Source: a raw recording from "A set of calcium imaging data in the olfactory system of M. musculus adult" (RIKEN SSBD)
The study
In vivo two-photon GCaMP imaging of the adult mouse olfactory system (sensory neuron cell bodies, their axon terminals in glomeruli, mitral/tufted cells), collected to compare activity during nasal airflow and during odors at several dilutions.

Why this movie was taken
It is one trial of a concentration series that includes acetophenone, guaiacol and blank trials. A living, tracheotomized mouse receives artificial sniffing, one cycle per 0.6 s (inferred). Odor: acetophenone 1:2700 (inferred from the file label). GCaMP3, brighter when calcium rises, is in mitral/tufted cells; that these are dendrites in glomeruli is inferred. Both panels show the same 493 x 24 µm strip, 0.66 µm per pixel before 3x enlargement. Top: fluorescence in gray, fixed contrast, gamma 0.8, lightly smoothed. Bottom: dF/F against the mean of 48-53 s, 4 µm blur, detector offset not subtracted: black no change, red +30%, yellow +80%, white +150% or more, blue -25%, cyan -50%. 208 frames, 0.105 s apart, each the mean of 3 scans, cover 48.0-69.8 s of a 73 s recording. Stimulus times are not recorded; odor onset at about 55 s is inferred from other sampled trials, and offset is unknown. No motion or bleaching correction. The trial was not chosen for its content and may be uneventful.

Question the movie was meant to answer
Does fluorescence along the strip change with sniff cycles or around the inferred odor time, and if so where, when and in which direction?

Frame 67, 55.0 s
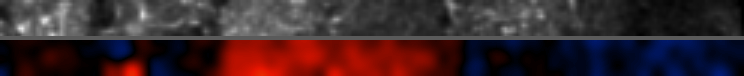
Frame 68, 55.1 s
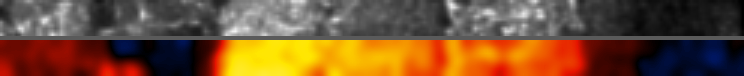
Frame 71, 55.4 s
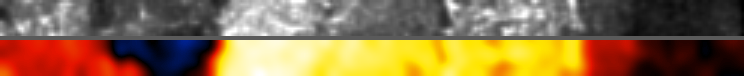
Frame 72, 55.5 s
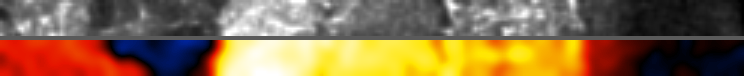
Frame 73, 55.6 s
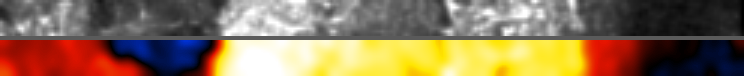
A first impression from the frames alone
Brief excitation turns into a deep loss of calcium that outlasts the odor by at least 8 s. Seen: the tuft rises to about +30% by 55.4-55.5 s, crosses its mean near 55.9 s, is about 35% below at 56.6 s and about 45% below at 57.3 s. It then stays flat to 69.8 s while the third tuft drains and the neighbour regains its rhythm. Faint processes remain in place. The decline spreads over 2-3 sniffs, although this same tuft swung through about 25-30% within 0.3 s at baseline, so slow indicator decay alone is unlikely. Earlier notes report the loss at two stronger acetophenone doses and not with guaiacol or a blank. Inference: very sensitive sensory neurons may enter depolarization block or deep adaptation, or the dendrites may receive lasting inhibition. Loss of the airflow pulse together with the mean favours lost sensory input, but does not prove it. A local depth change remains the main technical alternative.

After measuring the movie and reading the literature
Odor burst, then lasting silence in one glomerulus
In one mouse, a relay station of the smell system flared for about a second to acetophenone and then lost most of its calcium signal and its beat with each sniff, until recording ended at least 8 seconds after the odor appeared to stop, in 3 of 3 acetophenone trials; the cause is untested.

What cannot be settled comes first. No sensory-terminal imaging, drug block or calcium-independent channel exists in these files, so the cause is inferred. This is one mouse, one trial per dose, with odor, dose and timing inferred from labels and signals.

What is seen is clear. In the 1:2700 acetophenone trial the left end tuft, which pulses with each artificial sniff, rises to +44% at 55.5 s, is below its own sniff trough for good from 56.3 s, and then lies flat at -71% (gray panel; about -50% on the offset-containing color scale) until the excerpt ends. Its rhythm falls to 1% of baseline, no more than at an off-target frequency. With odor ending near 61.3 s, the silence outlasts it by at least 8 s. The same happens in 3 of 3 acetophenone trials with almost the same floor, and in 0 of 2 others. The neighbour moves less than about 0.1 pixel and keeps its brightness. Three-scan averaging dims a 0.6 s rhythm by only about 5% everywhere, so processing did not make it.

The tuft is not alone. Rhythm is lost for at least 1 s in 16 of 24 region-trials with acetophenone and in 0 of 16 without. Sensory neurons that stop firing when overdriven would explain burst, loss of airflow drive and common floor; I put this at about 0.6.

Several measurements go against it. Post-odor loss grows with dose in only 3 of 8 regions, and one (t5) keeps a strong rhythm after the highest dose while losing it after the lower two. This tuft is silenced later at higher dose. The adjacent tuft loses its rhythm at 1:2700 with almost no excitation, and this tuft dips in guaiacol without excitation; both suggest inhibition. Lasting glomerular inhibition, on dendrites or sensory terminals, therefore stays at about 0.28. The blank excites this tuft, perhaps through trace acetophenone, and its baseline image differs, so it is a weak control.

The likely source paper was not found, and the label Fig6-S6 means it may plot these traces. The nearest opened paper, the review PMC8369031, predicts very transient responses in the most sensitive glomeruli. Mutant sensory neurons silenced by depolarization are known (PMC7198493), and inhibition explains non-monotonic output in PMC11908152. What I did not find in print is loss below the pre-odor level, airflow rhythm included, outlasting the odor in a mitral/tufted glomerulus. Imaging sensory terminals of this glomerulus for a minute, with inhibition blocked, would decide it.

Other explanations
- Lasting inhibition in the glomerulus (on dendrites, or presynaptic on sensory terminals): about 0.28, raised after the recheck because of t2 at 1:2700 and the guaiacol dip. Against: it would have to remove at least 96% of the rhythm for at least 8 s after odor while t2 has its rhythm back at 61.3 s. Not excluded.
- Mitral/tufted cell's own block or after-hyperpolarization: about 0.06. Block should hold calcium up; here it is low.
- Odor antagonism of constitutive receptor activity: about 0.03. Does not explain the initial excitation.
- Local depth or focus change: about 0.01. Neighbour shift at most 0.1 px, fixed texture, same floor in three trials. No calcium-independent channel exists to close this.
- Bleaching or damage: about 0.01. Neighbour keeps its brightness; tuft is bright at the start of all five movies, though trial order is unknown.
- Slow indicator or failed sniff flow: rejected. Other regions keep or regain the rhythm in the same frames.

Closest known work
Nearest opened: PMC8369031 (passages; review). It says sensory neurons at strong doses fire a few spikes then go silent, predicts 'extremely transient' responses in the most sensitive glomeruli, and says bulb imaging shows more robust responses. Same: transient response then silence. Left as new: seen in mitral/tufted dendrites, falls below the pre-odor level with the airflow rhythm lost, and outlasts the odor.
- PMC7198493 (opened at passages): OMP-lacking sensory neurons burst then are silenced by depolarization, to odor and mechanical stimuli. Differs: ex vivo, mutant; wild type kept firing.
- PMC11908152 (opened at passages): sensitive mitral/tufted glomeruli give smaller responses at high dose, explained by inhibition; acetophenone included. Differs: dose-response shape in the passages read.
- PMC4585128 (opened at passages): 30 s odor reduces later odor responses for minutes, peripheral origin. Differs: partial habituation.
- PMC8474650 (opened at passages): output adapts while input stays stable; supports the bulbar rival.
- PMC5890244 (opened at passages): M72 glomerulus and acetophenone; first sniff analysed.
- PMC6666444, Lecoq 2009 (not openable; cited in PMC4585128): peripheral adaptation at high dose in rat glomeruli; possibly the nearest primary result.

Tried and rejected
- Focus, motion, saturation, repeated frames, bleaching: do not explain it.
- Averaging or excerpting: a 0.105 s mean of 3 scans lowers a 0.6 s rhythm by only about 5% (calculation), equally in every region and before and after odor, so it cannot erase one tuft. The 4 um blur affects only the color panel border; light smoothing of the gray panel is likewise static. Black level makes -71% versus -50% uncertain, not the loss. The excerpt stops at 69.8 of 73 s, so a later return is unseen.
- Loss unique to this tuft: rejected, 16 of 24 region-trials go silent for at least 1 s with acetophenone.
- General dose- and sensitivity-ordered recovery: not supported (3 of 8 regions; t5 against).
- 'Stronger dose silences faster': reversed in this tuft; but t3, t4 and edge do go silent earlier at 1:100.
- Blank as a null: it excites this tuft from 55.7 s. Controls are also imperfectly matched: tuft baseline 0.24 in the blank and 0.40 in guaiacol against 0.33 here, and baseline image correlation 0.85 and 0.93.
- Regions are hand-set and assumed, not shown, to be separate glomeruli.
- First registration script failed, rerun as a check.

